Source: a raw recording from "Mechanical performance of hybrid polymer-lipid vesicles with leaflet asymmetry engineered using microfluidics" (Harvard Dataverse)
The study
The authors use microfluidics to make giant vesicles from the phospholipid DOPC, the block copolymer PEG-b-PLA, or both, with the same or different compositions in the two membrane leaflets. They test membrane stretching by micropipette aspiration and lateral lipid mobility by photobleaching. Everything is cell-free; nothing shown is alive.

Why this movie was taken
It is one aspiration recording, in which suction through a glass pipette loads the membrane of a single vesicle. This vesicle's composition is not recorded, so it cannot be assigned to a lipid, polymer, symmetric or asymmetric group. The view is greyscale bright field with no fluorescent marker; the pipette enters from the right. The protocol raises suction in increments (controller range 0-25 mbar), but the pressures and step times here are unknown, as are the pixel size, frame interval and real duration. All 110 frames of the authors' compressed analysis video are kept, with the border cropped and one fixed contrast. Nine tracking markers, on the vesicle's left and upper right edge and on the membrane tip inside the pipette, were filled in from surrounding pixels; small smudges or gaps in the outline there are artefacts.

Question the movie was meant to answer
How do the vesicle outside the pipette and the membrane inside it respond to suction over the recording?

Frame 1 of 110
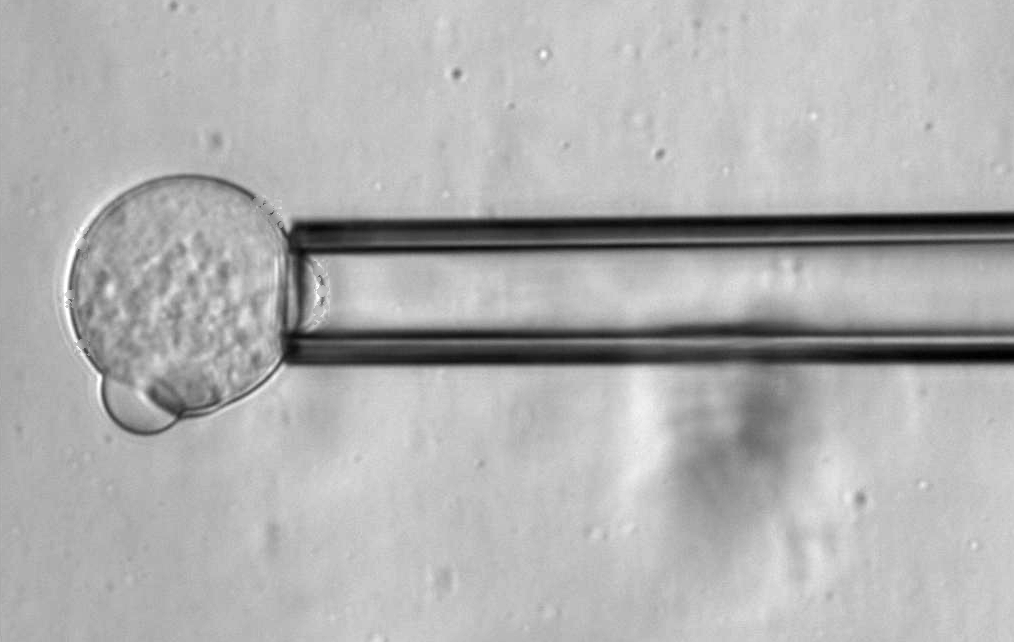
The vesicle is a cell-free sac: one thin membrane of DOPC, PEG-b-PLA or both, in two leaflets, enclosing an aqueous interior. The molecules are held together by the hydrophobic effect, so the membrane bends easily but resists increases in its area. In lipid vesicles water crosses the membrane readily while solutes hardly do (PMC4197780), so any water squeezed out would concentrate the trapped solutes and be drawn back; suction of tens of millibar should therefore leave enclosed volume nearly constant. Suction should first pull out slack area stored in thermal undulations and folds. Once that is spent, a longer tongue in the pipette requires real stretching, so tongue length against pressure reports bending and then area elasticity, up to rupture.

At the start, the vesicle is already sealed on the pipette mouth and held under some suction. Its membrane bulges into the bore as a shallow cap, shorter than the bore's radius, while the body outside remains round and smooth, so tension is probably low but not zero.

The vesicle is not a perfectly simple shell. Its grainy texture suggests trapped small vesicles, droplets or aggregates, inside or on its surface. A clear lobe sits on the side away from the pipette, with a smaller rounded body just inside its base; they are probably adhering smaller vesicles or residual oil from production. If the lobe is connected to the main membrane, it could supply extra area.

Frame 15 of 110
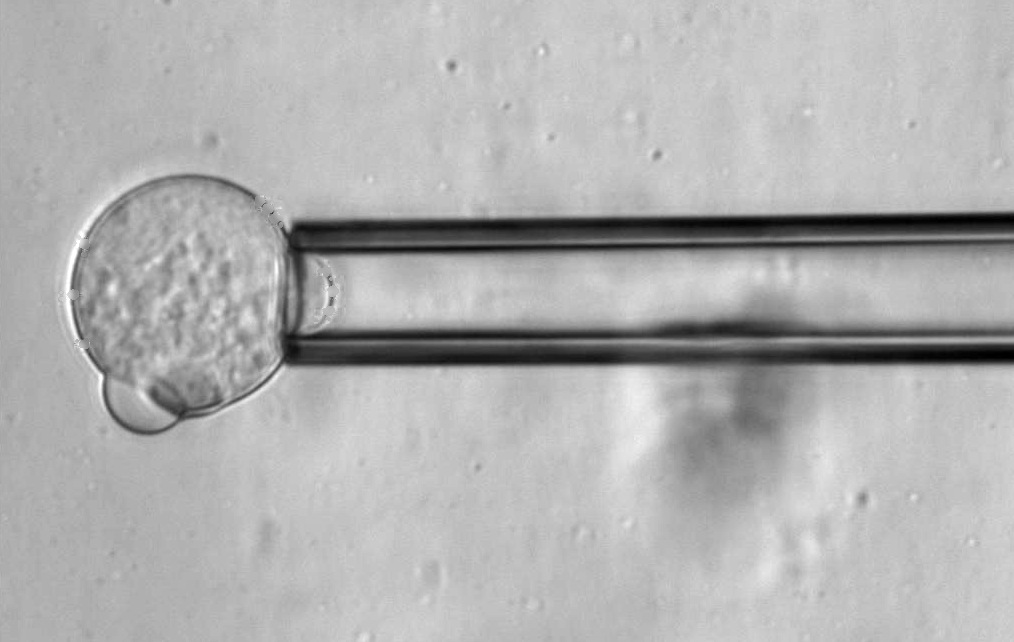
The vesicle is yielding slightly to suction: its membrane cap has crept a little deeper into the bore, with no sudden jump, and has become more strongly curved, though it is still shorter than the bore's radius. The far side of the body and its attached lobe have shifted slightly toward the pipette, whose mouth has not moved, while the body's height is almost unchanged. The vesicle is therefore mostly being drawn onto the mouth as a unit. The small volume entering the bore would shrink so large a body by less than can be judged here.

The new cap needs only a little extra membrane area, probably supplied mainly by smoothed thermal undulations, with perhaps slight stretching. Without pressures, these sources cannot be separated, nor can a suction step be told from slow creep at constant suction. The lobe keeps its size, so there is no sign yet that it feeds membrane to the tongue.

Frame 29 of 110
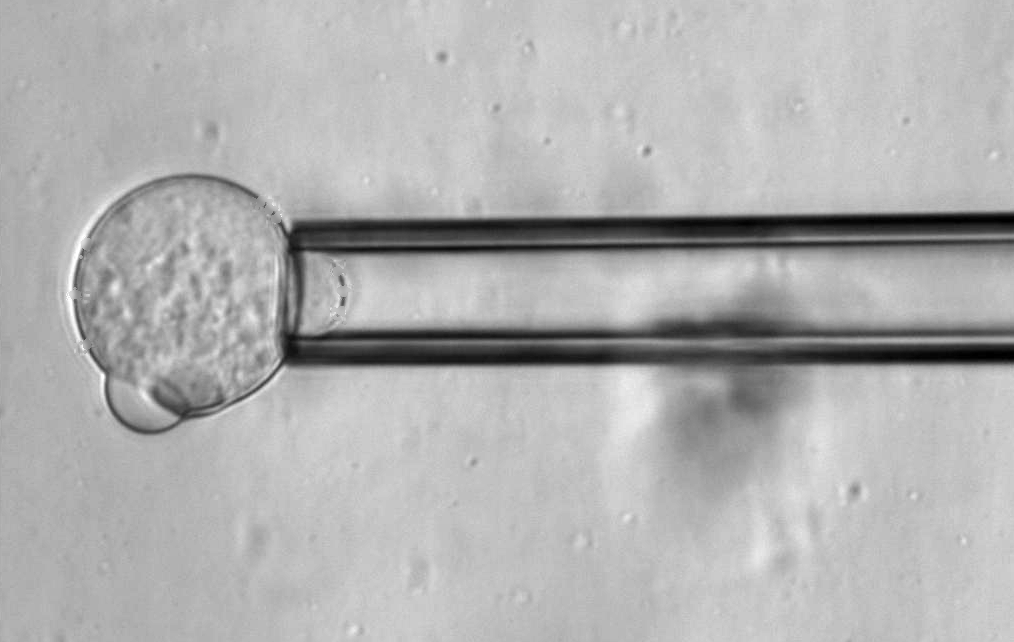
The vesicle keeps giving membrane to the pipette, gradually and without a jump: the cap has deepened into a nearly full dome, about as long as the bore's radius or slightly longer. This matters mechanically. A shallow cap can balance more suction by curving more tightly, but once it is a hemisphere its curvature is set by the bore, so any further suction must be carried mainly by higher membrane tension.

By proportions, the added tongue needs only around 1% more membrane area at constant volume, and shrinks the body's radius by well under 1%, which fits its unchanged height. The far edge and lobe have edged slightly closer to the fixed mouth as the body is drawn onto it. Smoothing of undulations could supply this area, probably with a growing share of true stretching. The outline remains intact and the lobe unchanged, so neither leakage nor membrane transfer from the lobe is evident.

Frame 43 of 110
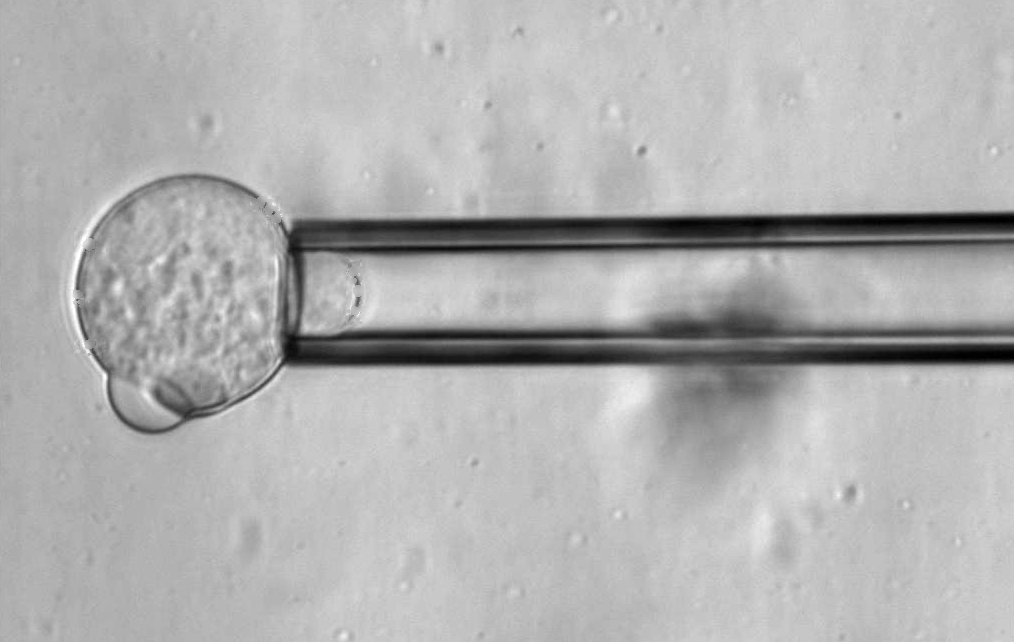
The membrane inside the pipette has changed from a dome to a short tongue: its sides now run along the bore behind a rounded tip, and it reaches about 1.4-1.5 bore radii past the mouth. It lengthened gradually, with no visible jump or slip. With the tip's curvature now set by the bore, tighter curvature can no longer balance more suction, so the tongue has become a more direct gauge of membrane area.

By proportions, this extension needs roughly another 1.5% of area at constant enclosed volume, bringing the total since the start to about 3%. In other fluid membranes, flattened undulations can supply a percent or so, so direct stretching, with molecules spaced farther apart, probably contributes increasingly here. Slow creep could also add length.

The far edge has shifted slightly toward the mouth while the body's height is essentially unchanged, and the lobe shows no clear change. Nothing suggests rupture or membrane feeding from the lobe.

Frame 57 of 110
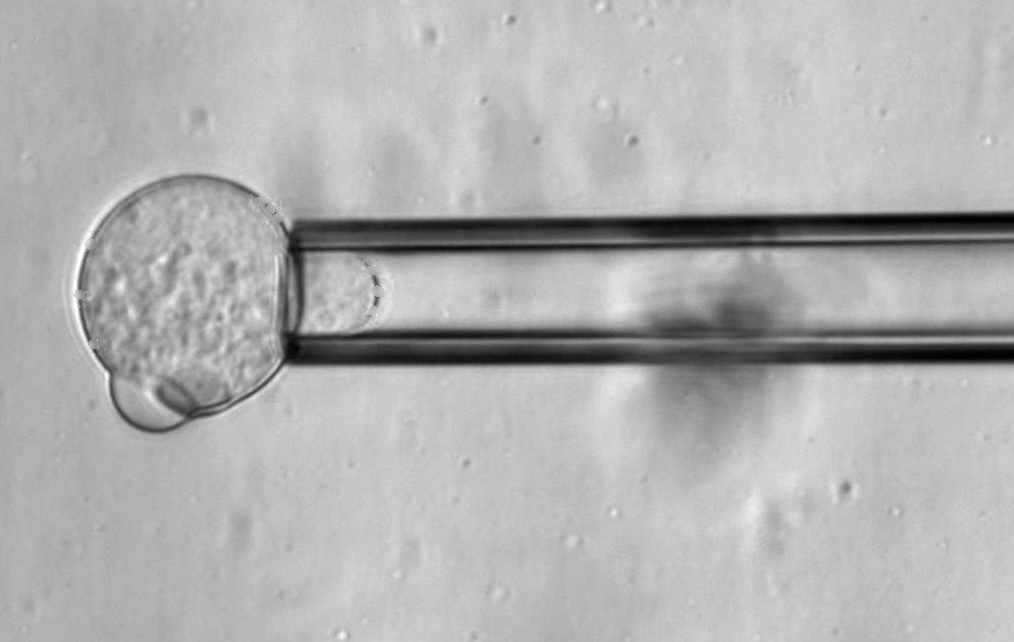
The vesicle is still paying membrane into the pipette, slightly faster than before but without a visible jump, slip or pause. The tongue has grown from about 1.4-1.5 to 1.9 bore radii while keeping its rounded tip and bore-limited width, so the added length is nearly all new cylinder.

By proportions, this needs about another 2% of area at constant volume, for a running total near 5%. In other fluid membranes that exceeds what flattened undulations usually supply and reaches the 2-5% at which lipid vesicles generally rupture (PMC8564416, PMC4813965), so real stretching is now a likely main contributor. Hidden folds could make the true strain smaller. The smooth advance could reflect steadily rising suction, closely spaced steps or creep.

The far edge has moved only slightly toward the mouth and the body's height is unchanged, as expected for so small a volume transfer. Grains are visible inside the tongue, so the vesicle's contents probably enter with its membrane. The outline is intact. The lobe's exposed wall has become slightly flatter, its radius of curvature about 6% larger than at the start, probably because rising tension in the main membrane pulls outward on the junction between them.

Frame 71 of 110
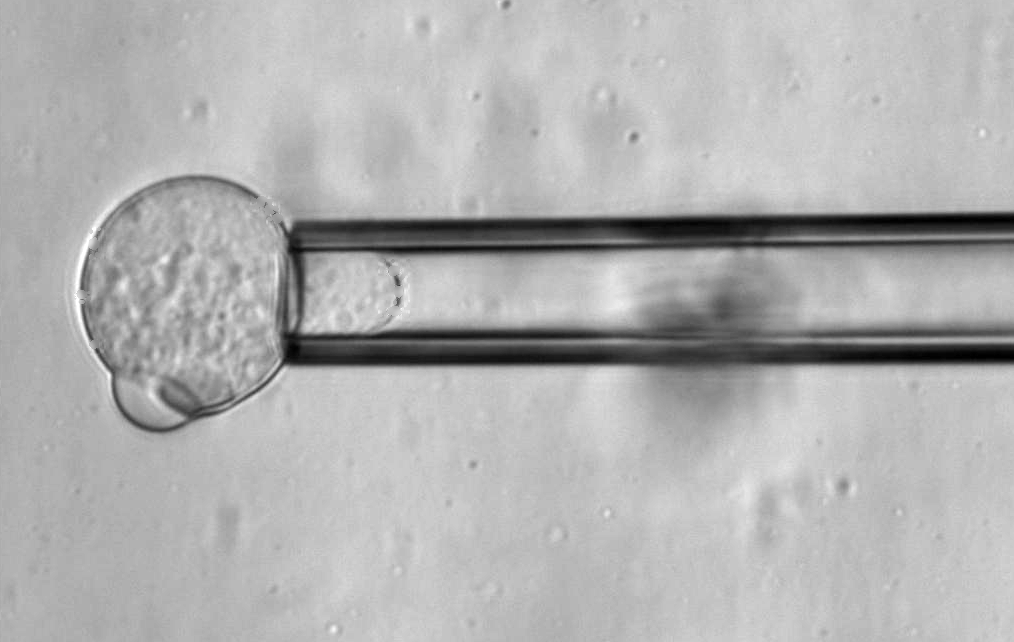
The vesicle keeps giving membrane to the pipette and is gradually doing so faster: over this interval the tongue advanced about a fifth more per frame than over the last, so it is not stiffening to a stop, yet there is no runaway. The tongue has grown from about 1.9 to 2.5 bore radii without a visible jump, keeping its rounded tip and bore-limited width. Grains still fill it, which supports the idea that vesicle contents enter with the membrane.

By proportions, this adds another 2% of area at constant volume, for a rough total of 7%. Lipid vesicles elsewhere generally rupture at or below about 5% strain, whereas some polymer vesicles reach about 20% (PMC4813965). That does not identify this membrane: flattened undulations and hidden folds could lengthen the tongue without equal stretching.

The far edge has moved slightly toward the mouth, and the body loses about as much volume as the tongue gains, so there is little sign of water leaving. The outline is intact and the lobe's wall is marginally flatter again, consistent with tension still rising; its flattening would free too little area to feed the tongue.

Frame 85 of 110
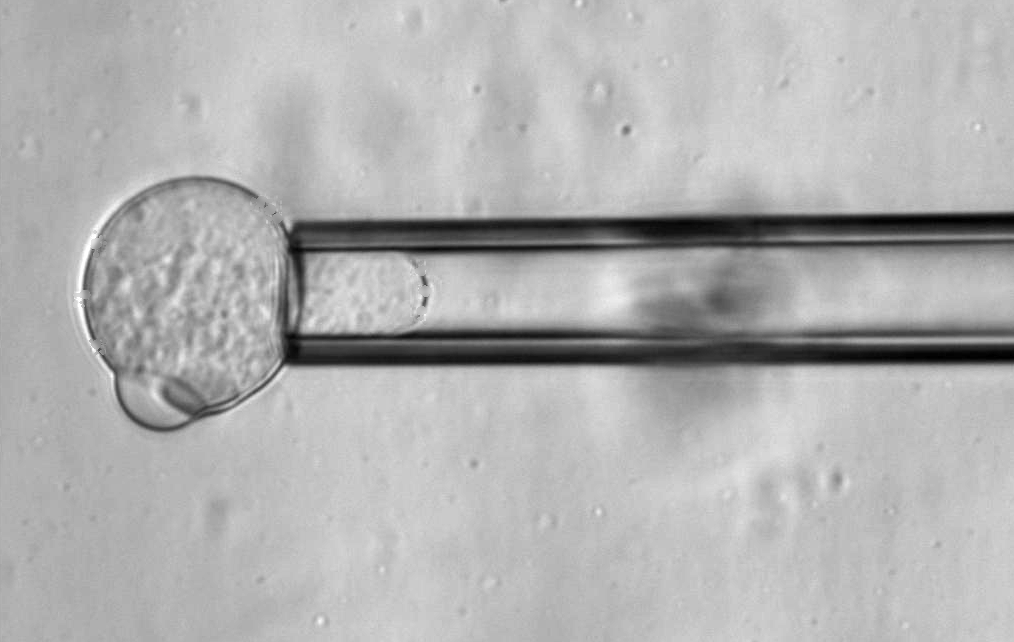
The vesicle is yielding to suction faster still: its tongue has lengthened from about 2.5 to 3.1 bore radii, a quarter more per frame than over the last interval, in small advances with no visible jump or stall. Grains fill the new length too, so the contents keep flowing in behind the tip.

By proportions, this step needs nearly 3% more area at constant volume, for a running total near 9-10%. That is well beyond the direct stretch most lipid bilayers survive elsewhere, but a pure DOPC vesicle recorded in this study also reached roughly 8% by the same geometry before it burst, so the figure alone does not show an unusually extensible membrane. Hidden folds and smoothed undulations probably supply part of it. Water loss is a weak explanation, because the body still gives up about the volume the tongue gains. Unreeling of slack alone should become harder as the reserve runs out, but without pressures the quickening advance cannot show whether the membrane softened or the loading sped up.

The far edge moves only marginally, and the body's height begins to fall by under 1%, consistent with slight shrinkage of the body. The outline is intact and the lobe shows no clear shrinkage, so neither rupture nor feeding from the lobe is evident.

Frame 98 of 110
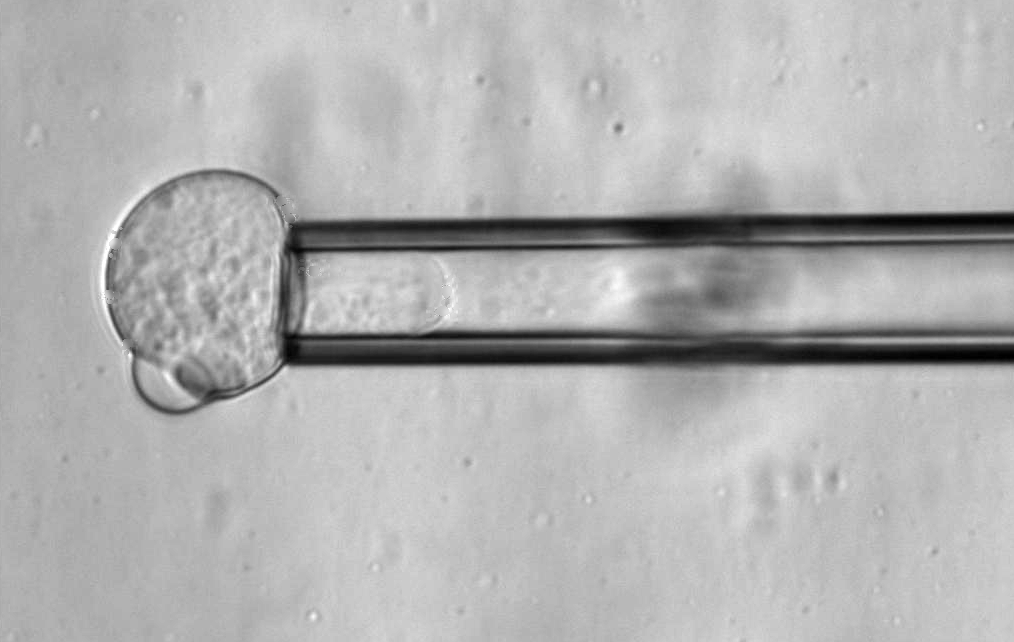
The vesicle has reached its limit: after a slowly quickening advance, its membrane most likely ruptured at or near the tip of the tongue. The tongue first crept from about 3.1 to 3.7 bore radii, adding roughly 2-3% apparent area and bringing the running total to about 12%. At about frames 95-96 the tip stopped and faint grains showed just beyond it. Over the next two frames the body shrank visibly, its far edge and lobe jumped toward the fixed mouth, and grains appeared some four bore radii past the former tip, partly streaked as if flowing.

By proportions, the body lost very roughly a fifth of its volume, comparable to the grain-filled stretch of bore beyond the tip. Enclosing that stretch in an intact tongue would need a further area jump of roughly 15%, so a pore letting contents escape is the better reading, though a sudden surge of membrane is not excluded. The faint arc left at the old tip may be a compression remnant or torn membrane held on the glass.

The outer outline remains smooth and rounded, so the breach probably lies in the tongue. The lobe survives, and its wall, which had flattened by about a tenth under load, snaps back to its starting curvature within these frames. That recoil suggests the lobe is mechanically joined to the main membrane, whose tension has just been lost.

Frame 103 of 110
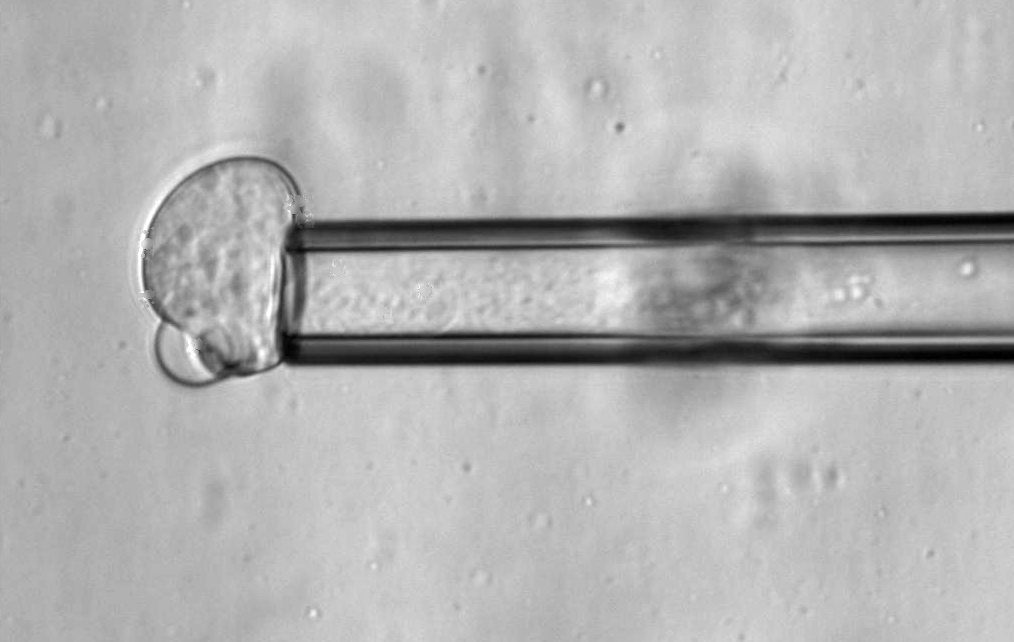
The vesicle is emptying into the pipette through a breach that shows no sign of resealing. Its far edge retreats toward the mouth by about the same amount each frame, and the body loses very roughly another 30% of its volume. Grains now stream along the bore, and bright round particles, probably released contents, travel some 16 bore radii past the mouth. The leading one covers about 1.6 bore radii per frame, which traced back puts it at the old tip when the tongue stopped advancing. An intact tongue that long would need far more area than the body has given up, which strengthens the case for rupture over a surge of whole membrane. The old tip arc fades in place while grains pass it, as a compression remnant or a torn rim would.

In other vesicles, tension holds a pore open and edge tension closes it once tension falls, unless a micropipette sustains the tension (PMC8188222); continued suction probably keeps this one open. The remaining body stays smoothly curved rather than crumpling, so membrane is probably drawn inward along with the fluid. It deforms unevenly, leaning over the rim opposite the lobe, while the lobe's side flattens and its base looks folded, perhaps gathered membrane. The lobe itself does not empty but rounds up further, its wall more tightly curved than at the start, suggesting a separate compartment released from the pull of the main membrane.

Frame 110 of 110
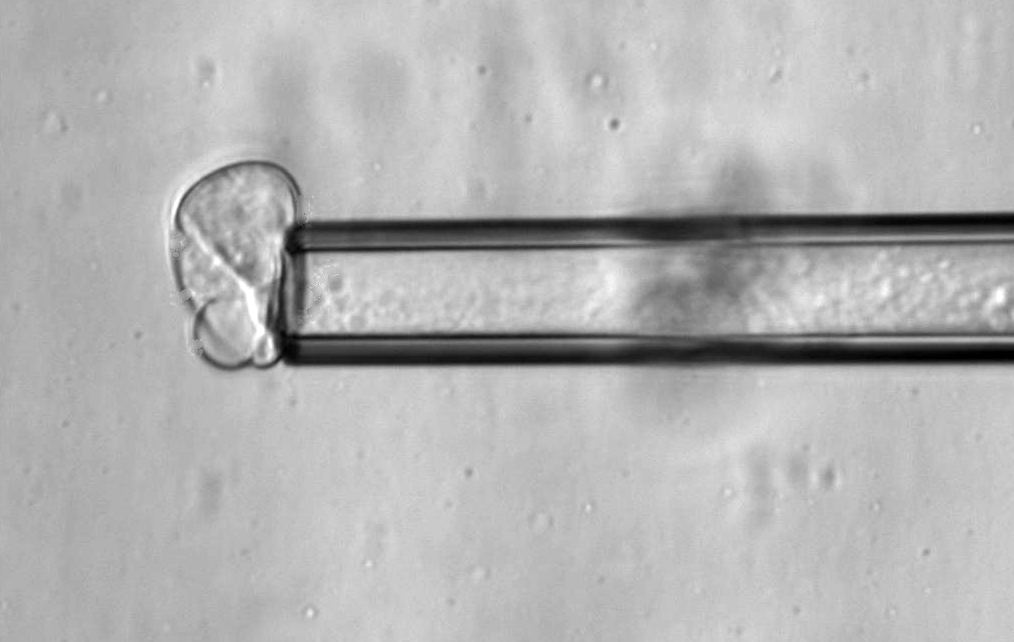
The vesicle is still draining through its breach, at roughly two-thirds the earlier rate, and its membrane now buckles as well as being drawn inward. The far edge keeps retreating toward the mouth, and the body loses very roughly another third of its volume while coarse bright particles stream down the bore. A crease starts at the lobe's base and lengthens until it crosses the body, so fluid is probably leaving faster than membrane can follow, and the surplus folds. The line could instead be an internal wall between compartments, exposed as the body shrinks.

The lobe is dragged almost to the mouth, separated from it only by a small bleb, and rounds up into a nearly complete sphere rather than emptying, further evidence of a separate sealed compartment. A smaller round body beside it, the one first seen inside the lobe's base, narrows and is no longer distinct at the end; whether it was aspirated, hidden or broken is unclear.

Overall, the vesicle yielded gradually, probably ruptured inside the pipette, then collapsed without visible resealing. The recording ends before it is empty.

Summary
The vesicle is a cell-free fluid sac whose thin membrane bends easily but resists gains in area. Suction therefore first draws out slack, then stretches the membrane. At frame 1 its cap in the pipette was shallow; by frame 29 it was nearly a hemisphere, and from frame 43 a tongue with bore-limited width. The tongue grew smoothly, and ever faster, from about 1.4-1.5 bore radii to 3.7 just before failure, while the body gave up about the volume the tongue gained. At constant volume this needs about 12% more apparent area, probably a mix of smoothed undulations, hidden folds and stretching; water loss can explain little of it.

At about frames 95-96 the tip stopped and the membrane most likely ruptured inside the pipette; by frame 98 the body had shrunk abruptly and grains lay well beyond the former tip. Through frames 103 to 110 the contents streamed down the bore, and the body folded or exposed an internal wall. It lost very roughly 60% of its volume in all, without visible resealing.

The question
Partly answered. The shape response is clear: the membrane inside the pipette deepened from cap to dome to tongue (frames 1, 29, 43, 71), while the body outside stayed nearly round and was drawn slightly toward the mouth. The response then switched from gradual extension to sudden collapse and drainage (frames 98, 103, 110). Rupture is the best reading, because an intact tongue reaching the distant grains would need implausibly large area, but the pore itself is never resolved.

The mechanical response is not answered. Without pressures, scale or timing, neither stiffness nor rupture tension can be obtained, and stretching cannot be separated from creep or unfolding. A pure DOPC vesicle from the same study reached roughly 8% apparent area before bursting, so the 12% here does not identify the membrane. One vesicle of unknown composition supports no group comparison.

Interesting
1. The tongue's advance more than tripled, from about 0.015 bore radii per frame at the start to about 0.05 before rupture. This could mean softening, creep or simply faster loading. The trend is sure, its cause unknown. Holding suction constant, then releasing it, would separate creep from elastic recovery; a membrane dye and impermeant volume marker would expose hidden folds and any water loss.

2. The lobe's wall flattened by about a tenth as suction grew, regained its starting curvature within about three frames of rupture, then rounded up while the main body emptied. It is probably a separately sealed compartment or an oil droplet whose junction feels the main membrane's tension (moderate confidence). Membrane and oil dyes, plus photobleaching across the junction, would distinguish these and test membrane continuity; stepping suction up and down would show whether lobe curvature tracks tension.

3. The breach showed no visible resealing, and a line spread across the body (frame 110). The vesicle took more than a dozen frames to collapse, whereas the DOPC vesicle was gone from the mouth within a few frames of bursting; frame timing is unknown in both, so the rates cannot be compared. Suction may hold the pore open while surplus membrane folds, or an internal wall may be exposed (low confidence). Cutting suction at rupture would test resealing; confocal imaging of labelled membrane would tell a fold from a wall.

